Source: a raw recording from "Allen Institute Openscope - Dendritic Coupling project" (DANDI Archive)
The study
The authors image two depths of mouse visual cortex at once, one aimed at distal apical dendrites and one at cell bodies, to ask whether their coupling depends on how well visual input matches predictions. Mice were habituated to Gabor-patch sequences and natural movies, whose patterns were violated in later sessions.

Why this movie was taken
It is one of many recordings in the collection, not chosen for what it shows. Awake, head-fixed female mouse 641331 (Rbp4-Cre;Camk2a-tTA;Ai93, 183 days old), free to run on a wheel; lateromedial visual area (LM). Layer 5 pyramidal neurons express GCaMP6f (brighter when calcium rises with activity). Two-photon; left panel nominally 60 µm deep (apical dendrites), right 295 µm (cell bodies); a bright cell can ghost at the same spot in the other panel. Gabor sequences throughout (four 0.3 s images, 0.3 s blank, every 1.5 s); pattern-violating sequences 7.9-12.1 and 28.9-31.6 s. Running about 6-12 s (2 s means 5, 15, 22 cm/s) and 24-26 s (6 cm/s), otherwise 0. 135 frames over 39.56 s, about 0.3 s apart; two raw frames averaged, then a 3-frame running mean, blurring fast events. Motion-corrected; smoothed more on the right; fixed contrast set separately per panel. Scale not recorded.

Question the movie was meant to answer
How does activity in each plane vary over time, and does it relate to regular or violating sequences, to running, or between planes?

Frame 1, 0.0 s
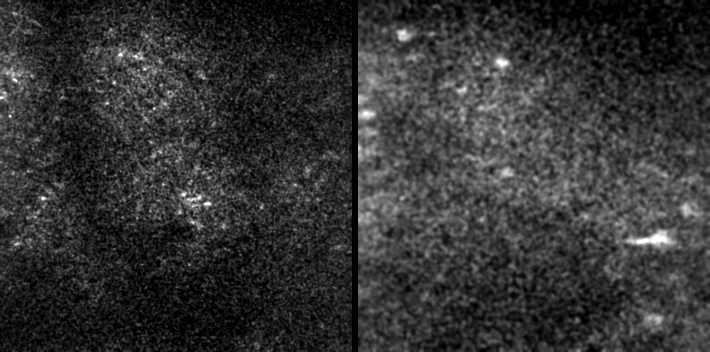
Layer 5 pyramidal neurons, the main output cells of visual cortex, collect two kinds of input at sites hundreds of micrometres apart. Basal and perisomatic synapses mostly carry local and feedforward drive, while the apical tuft near the surface receives much of the feedback from higher areas. In other preparations, tuft calcium spikes and back-propagating action potentials link the two compartments. Because spikes and dendritic events both let calcium in, GCaMP6f reports activity at each depth, and the experiment asks whether violated Gabor sequences or running change activity in either plane or in both.

At this moment the mouse is still and the sequences are regular. The tuft plane has only scattered bright points and short clusters, as expected where thin branches cross the plane, on a dim neuropil background; the dark band is probably the shadow of a surface vessel. In the deeper plane, a handful of compact, soma-like spots stand out from a diffuse haze, and the brightest has a tapering extension, perhaps a process lying in the plane. Activity therefore looks sparse, but one frame cannot separate active cells from those with high resting fluorescence, nor show which dendrites belong to which cells.

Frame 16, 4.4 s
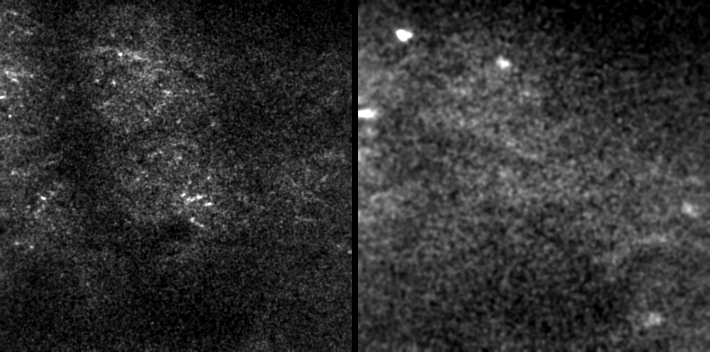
Individual layer 5 neurons take turns being active while the mouse stands still and the sequences stay regular. In the deeper plane, the elongated cell that was brightest at the start loses most of its GCaMP6f signal by 1.5 s and merges into the haze by 2.4 s, as expected when firing stops and calcium is cleared. Two neighbouring sources at the field's edge flare separately, near 1.5 s and 3.5 s, and a cell that had dimmed by 3.0 s is bright again at 4.4 s. These staggered transients probably reflect brief spike bursts in single cells rather than a shared population response. Three other soma-like spots stay fairly steady, so they may be high-baseline cells or tonically active ones.

The tuft plane shows no comparable burst: its main cluster persists, and some branch segments stand out a little more clearly, which slight focus drift could also explain. Somatic transients here therefore have no obvious tuft counterpart, though their tufts may lie outside this field.

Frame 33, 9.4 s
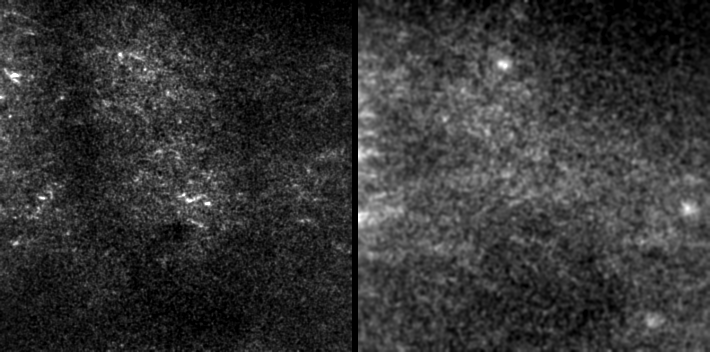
The two layer 5 neurons that were most active at 4.4 s fall quiet while another fires briefly, and neither running nor the violating sequences bring an obvious population response by 9.4 s. The upper cell dims steadily after 4.4 s and is nearly lost in the haze by 7.1 s, while the cell at the field edge fades more slowly, until about 8 s. Both declines begin before running (about 6 s) and before the violations (7.9 s), so neither can have started them. Lasting 2-4 s, they outlast the decay of an isolated GCaMP6f transient, so firing probably tapered off rather than stopped abruptly. A mid-field cell, dark at 4.4 s, brightens by 5.6 s and is lost by about 8 s, again starting before the run. A steadier soma stays bright until 8.6 s, then weakens.

In the tuft plane, a lone central point flares at 5.0-5.9 s and an upper cluster at about 5.6-6.2 s, loosely matching the mid-field cell; shared input, tissue movement or chance could explain that. A cluster at the edge is stronger from 8.9 s, possibly local dendritic calcium. Running can shift thin branches in and out of focus, however, and it now overlaps the violations, so neither can be named as the cause.

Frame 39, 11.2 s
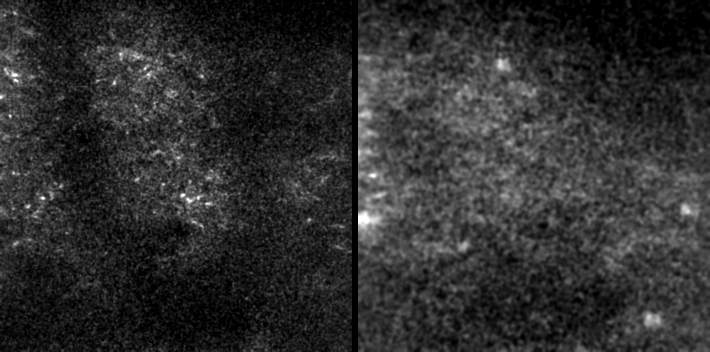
A different layer 5 source at the deeper plane's edge becomes active, well away from the two edge cells that flared in the first seconds, while the population still shows no shared response to the violations. It is faintly raised from about 8.3 s, climbs from 10.6 s and is among the strongest signals by 11.2 s. The rise fits spiking, but the source is cut off by the field edge, where tissue movement could also bring it into view. A small neighbouring point brightens from 9.7 s and stays up alongside it. Evenly spaced marks line this edge, but this point changes with the source, so it may be a process of the same cell. The soma-like spots elsewhere persist with only modest changes, and the surrounding haze shows no lasting rise.

In the tuft plane, the edge cluster that brightened at 8.9 s stays up to 11.2 s, starting before the somatic-plane source climbs. The central cluster breaks into separate points while short segments appear above it, which fits different parts of thin branches entering focus better than a coordinated calcium event. Running is now near its fastest and the violations continue, so the edge source's rise cannot be assigned to either, and no clear tuft counterpart accompanies it.

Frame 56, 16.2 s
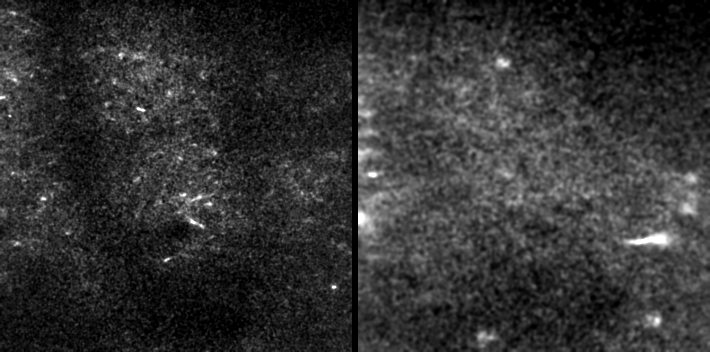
Several layer 5 neurons become active together about four seconds after the violations and running ended, so neither can be the immediate trigger. In the deeper plane, a cell with a tapering process, probably the elongated one that was brightest at the start, rises within a second: only a faint streak lies there from 12.1 to 15.4 s, but by 16.2 s it is the strongest signal. So abrupt a rise fits a spike burst. The edge source, which faded as running ended, brightens again with its neighbouring point, and a further source appears near the lower border. Beside a steady soma, a neighbour that flared near 13.0 s also brightens again.

In the tuft plane, a row of upper branch segments brightens briefly near 12.1 s, and another near the edge at 15.1-15.6 s. From 15.9 s several scattered segments stand out, including one mid-upper segment that had been strengthening since about 14 s. None lies directly above the elongated cell, which argues against ghosting. This is the clearest near-coincidence between planes so far, but it could be chance, and nothing shows that these dendrites belong to the active somata.

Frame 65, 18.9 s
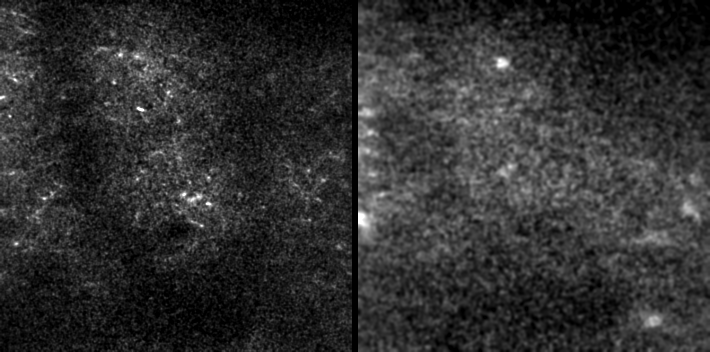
The joint activity at 16.2 s proves to be brief for most sources: the elongated layer 5 neuron probably fired one burst, then stopped. Its GCaMP6f signal stays high to 16.8 s, falls by about half by 17.4 s, then fades slowly to a faint streak by 18.9 s, as expected when calcium entry ends and indicator and clearance set the decay. Its tapering process loses its signal sooner, by 17.4 s, as a thin process that clears calcium faster might. The lower-border source is gone by about 17.1 s, and another elongated source opposite it shows only at 16.5-17.4 s. The edge source stays bright, and the upper soma changes little. The mouse is still, and regular sequences keep repeating without reviving the burst, so it does not follow every sequence.

In the tuft plane, a lower segment and an isolated point vanish by 17.1 s, while the mid-upper segment stays at its brightest through 18.9 s and neighbouring branches persist, which argues against a whole-field focus shift. Some tuft signals thus end before the elongated soma's and one outlasts it, so no single soma-tuft pair is evident. Back-propagating spikes or common input could still explain the shared onset, but chance remains possible for one episode.

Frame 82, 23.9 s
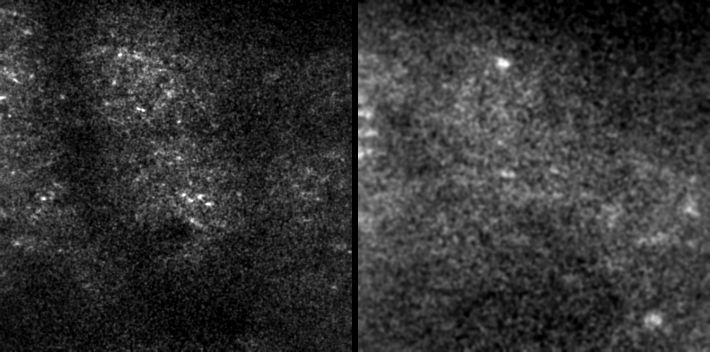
The layer 5 cell-body plane settles into near quiet as the edge source, the last strong signal there from the earlier episode, winds down. Its GCaMP6f signal declines in steps from 19.5 s, lingers at a low level from about 20.7 to 22.4 s and is lost in the haze by 23.9 s. That long tail probably reflects sparse residual firing, since an isolated GCaMP6f transient would clear sooner. The fall occurs while the mouse is still and regular sequences continue, so this source's activity need not track running or violations. A small elongated source flares beside the central cell at 23.0 s and is gone by 23.9 s, perhaps a brief burst or a process. The upper and lower steady somata persist, which again suggests high resting fluorescence or tonic firing.

In the tuft plane, the mid-upper segment that joined the 16.2 s episode dims near 20.1 s, returns by 21.0 s and is still clearly visible at 23.9 s. It outlasts every deeper source from that episode, so sustained dendritic calcium may continue without a visible somatic partner, or its soma may lie outside the field; slight focus changes could explain the dip. By 23.9 s several other fine segments look weaker, possibly from tissue movement as running begins.

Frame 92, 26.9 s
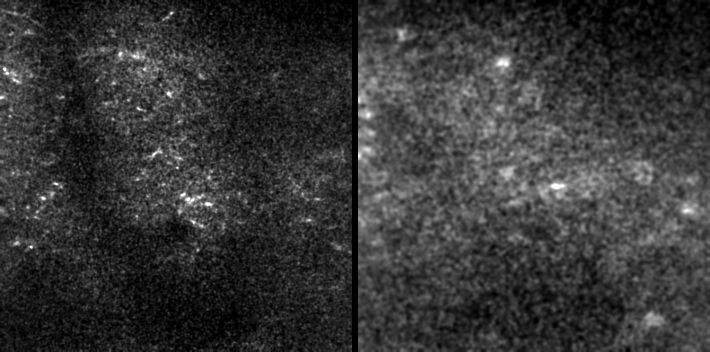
Activity in layer 5 passes quickly between small sources during this slower run, and as it ends the fluorescence between cells rises in both planes. In the deeper plane, a compact mid-field source with a short extension brightens by 24.5 s, joined by a small neighbour at 24.8 s, and both are gone by 25.4 s. In the tuft plane, an edge point and a second point brighten over the same second, on the same scan lines as the two deep sources. That fits a sudden tissue movement carrying thin processes through focus better than linked calcium.

As running ends (about 26 s), a paired streak becomes one bright elongated source by 26.9 s, the far-edge spot strengthens, and the corner cell that flared at 4.4 s reappears, perhaps firing weakly. A forked tuft branch above the central cluster strengthens from 26.3 s, and an isolated upper segment appears by 26.6-26.9 s, while the mid-upper segment that had stayed bright fades by 25.4 s. The background in both planes reaches its highest level so far, most in the right half of the deeper plane. Widespread activity of fine dendrites and axons after running could cause this, but the two backgrounds have risen and fallen together all along, so light shared between planes is possible and it is weak evidence for coupling. Violations have not yet resumed, so they cannot explain these rises.

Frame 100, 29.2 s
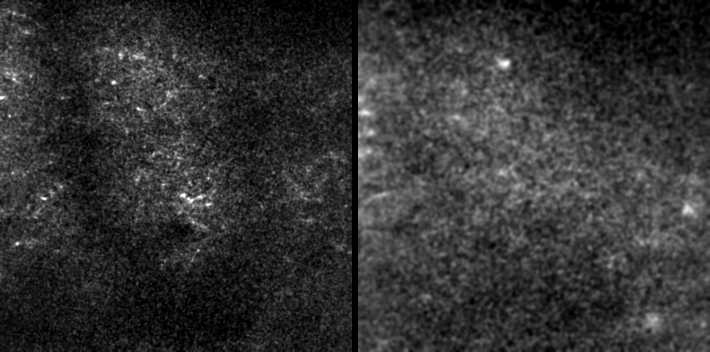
The layer 5 sources that lit up as running ended fall away about a second later, while the raised background in both planes persists until about 28.6 s. In the deeper plane, the elongated source is still bright at 27.2 s and lost in the haze by 27.8 s. A ring-like profile farther along, probably a soma whose nucleus excludes GCaMP6f, fades with it, and the corner cell weakens. In the tuft plane, the forked branch breaks up by 27.5 s and the isolated upper segment is gone by 27.8 s, while the central cluster persists and the mid-upper segment brightens again from 27.2 s.

A shared end to spiking and dendritic calcium could explain these losses, but the elongated source leaves no slow tail like the one after 17.1 s, and the upper soma turns into a tilted, two-lobed shape at the same time, so tissue settling after the run is a strong alternative. The background outlasts these spots by nearly a second, so it is not simply their glow. It drops between 28.3 and 29.2 s, beginning before or as the violations resume (28.9 s), so they need not have caused the fall. By 29.2 s, the new violations have produced no clear focal response in either plane, although only their first 0.3 s has passed.

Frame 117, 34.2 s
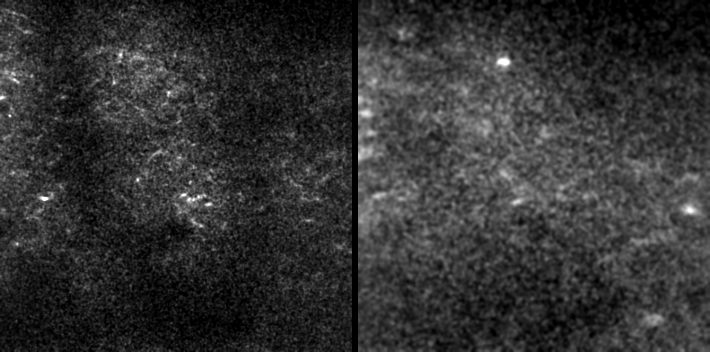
The new violations bring no sustained population response in layer 5, although one cell brightens while they run. In the deeper plane, the corner cell that flared at 4.4 s rises gradually from about 29.8 s, peaks at 31.0 s during the violations, is faint by 31.9 s and returns weakly near 34.0-34.2 s under regular sequences. Weak firing would fit this rise and fall. The upper soma is compact at both peaks, however, and at 30.1 and 33.4 s, when the corner cell is weaker, that soma looks tilted and a line of upper tuft segments stands out more, so small focus shifts from breathing or posture remain a strong alternative. A compact point lights up lower in the field only at 30.1-31.0 s.

The forked tuft branch that accompanied the corner cell at 26.9 s is no brighter at 31.0 s, and only a faint curve shows there at 34.2 s, so that pairing does not clearly repeat and gives little support for coupling. The background in both planes falls through the violations and is near its lowest from 31.9 to 34 s, the opposite of a population response.

By 34.2 s, a small elongated source lights up near the central cell, the far-edge spot strengthens and a tuft segment near the edge brightens. Local activity remains possible, but a focus shift could explain these rises.

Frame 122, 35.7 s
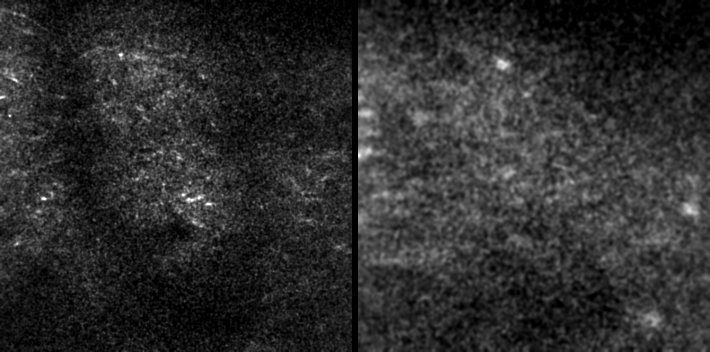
A brief shift of the tissue probably explains most of this episode better than synchronized layer 5 firing, although the mouse is still and the sequences are regular. In the deeper plane, the small elongated source near the central cell peaks at 34.5-34.8 s and is lost by 35.7 s. A compact point above it stands out only from 34.5 to 35.1 s, as do a crossed point and a second point in the tuft plane. Their different positions argue against simple ghosting, but the two deep sources lie on nearly the same scan lines as the tuft plane's crossed point and bright edge segment, as a jerk during one part of a frame could produce. A strong spike burst should also leave a longer tail. The lower steady soma dims at 34.2-34.8 s and recovers by 35.4 s, which movement through focus explains better than calcium.

As these sources go, the upper soma dims and tilts, the corner cell disappears, and the bright tuft edge segment weakens. A faint soma-like profile emerges by 34.8 s and persists through 35.4 s, softening by 35.7 s. This slower rise and fall leaves weak firing possible for that cell, but so is a cell entering focus, so this coincidence adds little evidence for coupling.

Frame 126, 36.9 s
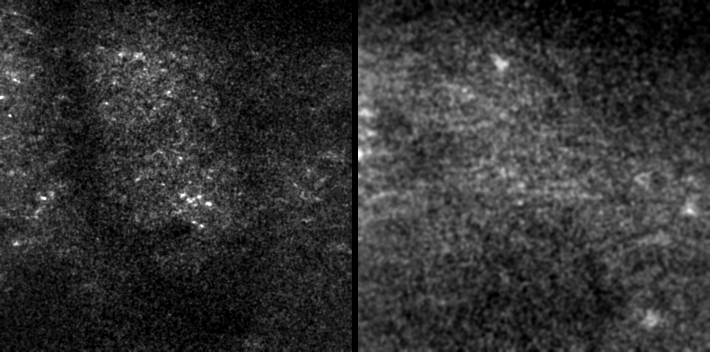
The layer 5 tissue probably shifts further relative to the focal planes, with no sign of a shared burst, although the mouse is still and the sequences are regular. In the deeper plane, the central cell loses its compact outline from 36.0 s and is only scattered specks by 36.9 s, while the faint soma-like profile that appeared at 34.8 s merges into the haze by 36.3 s. A faint ring emerges beside the far-edge spot at 36.6-36.9 s, probably another soma with a GCaMP6f-free nucleus coming into focus. The upper soma becomes angular, but the lower and far-edge spots persist.

Over the same second, the tuft plane's central cluster changes from short streaks to separate points, and more points stand out among the upper branches. Gains and losses together in both planes fit different parts of cells and dendrites entering focus. Local dendritic calcium remains possible, but this coincidence is no evidence for coupling. The similar regrouping at 11.2 s occurred during running, so running is not required for it.

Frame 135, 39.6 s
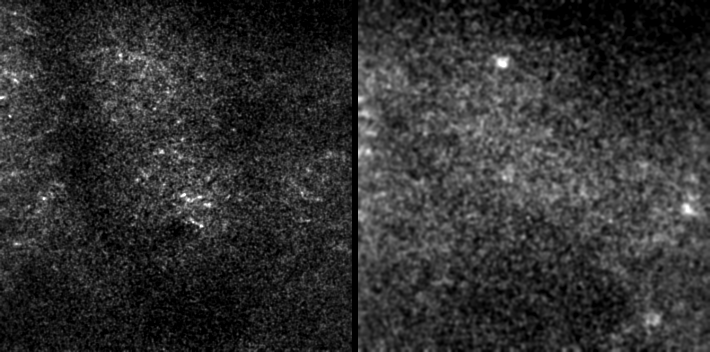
The layer 5 population ends the recording quiet, with the tissue probably drifting back toward its earlier focus while the mouse is still and the sequences are regular. In the deeper plane, the ring beside the far-edge spot is lost by 37.8 s, and the central cell returns at 38.4-39.0 s as a small crescent, perhaps cytoplasm beside a GCaMP6f-free nucleus. The upper soma becomes compact by 39.0 s, as the tuft plane's central cluster regains its short streaks. This reversal supports a focus shift over cells falling silent and firing again. A single upper tuft segment shows near 37.8 s and is gone by 38.4 s, possibly local calcium, without a clear somatic partner. The last frame is grainier, so its fainter points mean little.

Overall, activity was sparse and cell-specific, with no consistent link to violations or running. The 16-19 s episode remains the best, but unproven, hint of coupling between planes.

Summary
Layer 5 pyramidal neurons combine drive arriving near the soma with feedback to their apical tufts, and GCaMP6f reports calcium at both depths. Activity was sparse and mostly staggered. The elongated neuron, bright at 0 s, faded by 2.4 s; edge neurons flared separately near 1.5 and 3.5 s, and a corner cell near 4.4 s. A mid-field cell flared at 5.6 s, just before running, and was quiet by 8 s. During the first violations and fastest running, a different edge source brightened (10.6-11.5 s) while the population did not. The clearest episode came at rest: at 16.2 s the elongated neuron, that edge source and a lower-border source were bright together with scattered tuft segments. The elongated neuron decayed to 18.9 s and the edge source lingered to about 22 s, while one tuft segment stayed visible, with a brief dip, until about 25 s. As the second run ended, the background between cells rose in both planes to its highest level (26.3-28.6 s), then fell to near its lowest by 31.9-34 s. Brief spots near 24.8 and 34.8 s probably reflect tissue movement. A few somata stayed visible nearly throughout, either tonically active or high in resting fluorescence.

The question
Partly. The movie shows how activity varies: cell-specific transients in the deeper plane, changes in a largely persistent set of tuft segments, and a background that rises and falls together in both planes. It shows no consistent response to violations: no shared rise at 7.9-12.1 s, and a falling background at 28.9-31.6 s despite a weak rise in the corner cell. The edge source at 11.2 s overlaps running and violations, so neither can be credited. The background rose after the second, slower run but fell after the first, faster one, so running has no consistent effect either. Coupling remains unresolved. Brief spots coincided across planes more often than when one plane was shifted in time, but coincident spots tended to share scan lines, here and in two of three other recordings, including one from a mouse that never ran, so movement or scanning effects may contribute. The shared background may also include light leaking between planes, since both planes covary in all four recordings examined. In primary visual cortex, nearly all tuft events had a somatic counterpart, about 40% of somatic events faded before the tuft, and running raised activity without changing coupling (PMC6974354). Two violation blocks, temporal averaging and unmatched dendrites and somata leave weak or brief effects untested here.

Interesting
First, the elongated neuron rose within a second at 16.2 s and decayed over about two, at rest, as tuft segments also changed. This could be a spontaneous burst reaching tufts, or common input. I am fairly confident of the burst, but not of the link. Tracing its dendrites in a volume stack and testing many bursts against shuffled times would help.

Second, the edge source stayed active from 16.2 s to about 22 s, and one tuft segment from 15.9 s to about 25 s, while neighbours fell quiet. Cell-specific persistent activity is possible; confidence is low to moderate because the field edge cuts the source off and the segment's soma is unknown. Recentring the field, with simultaneous electrophysiology, could test this.

Third, at 24.8 and 34.8 s several spots flashed in both planes on matching scan lines, once while the mouse was still. A rapid tissue jerk, perhaps from a twitch or posture change, may carry thin processes through focus. I am moderately confident. An activity-independent fluorophore, alongside body video, would separate movement from calcium.

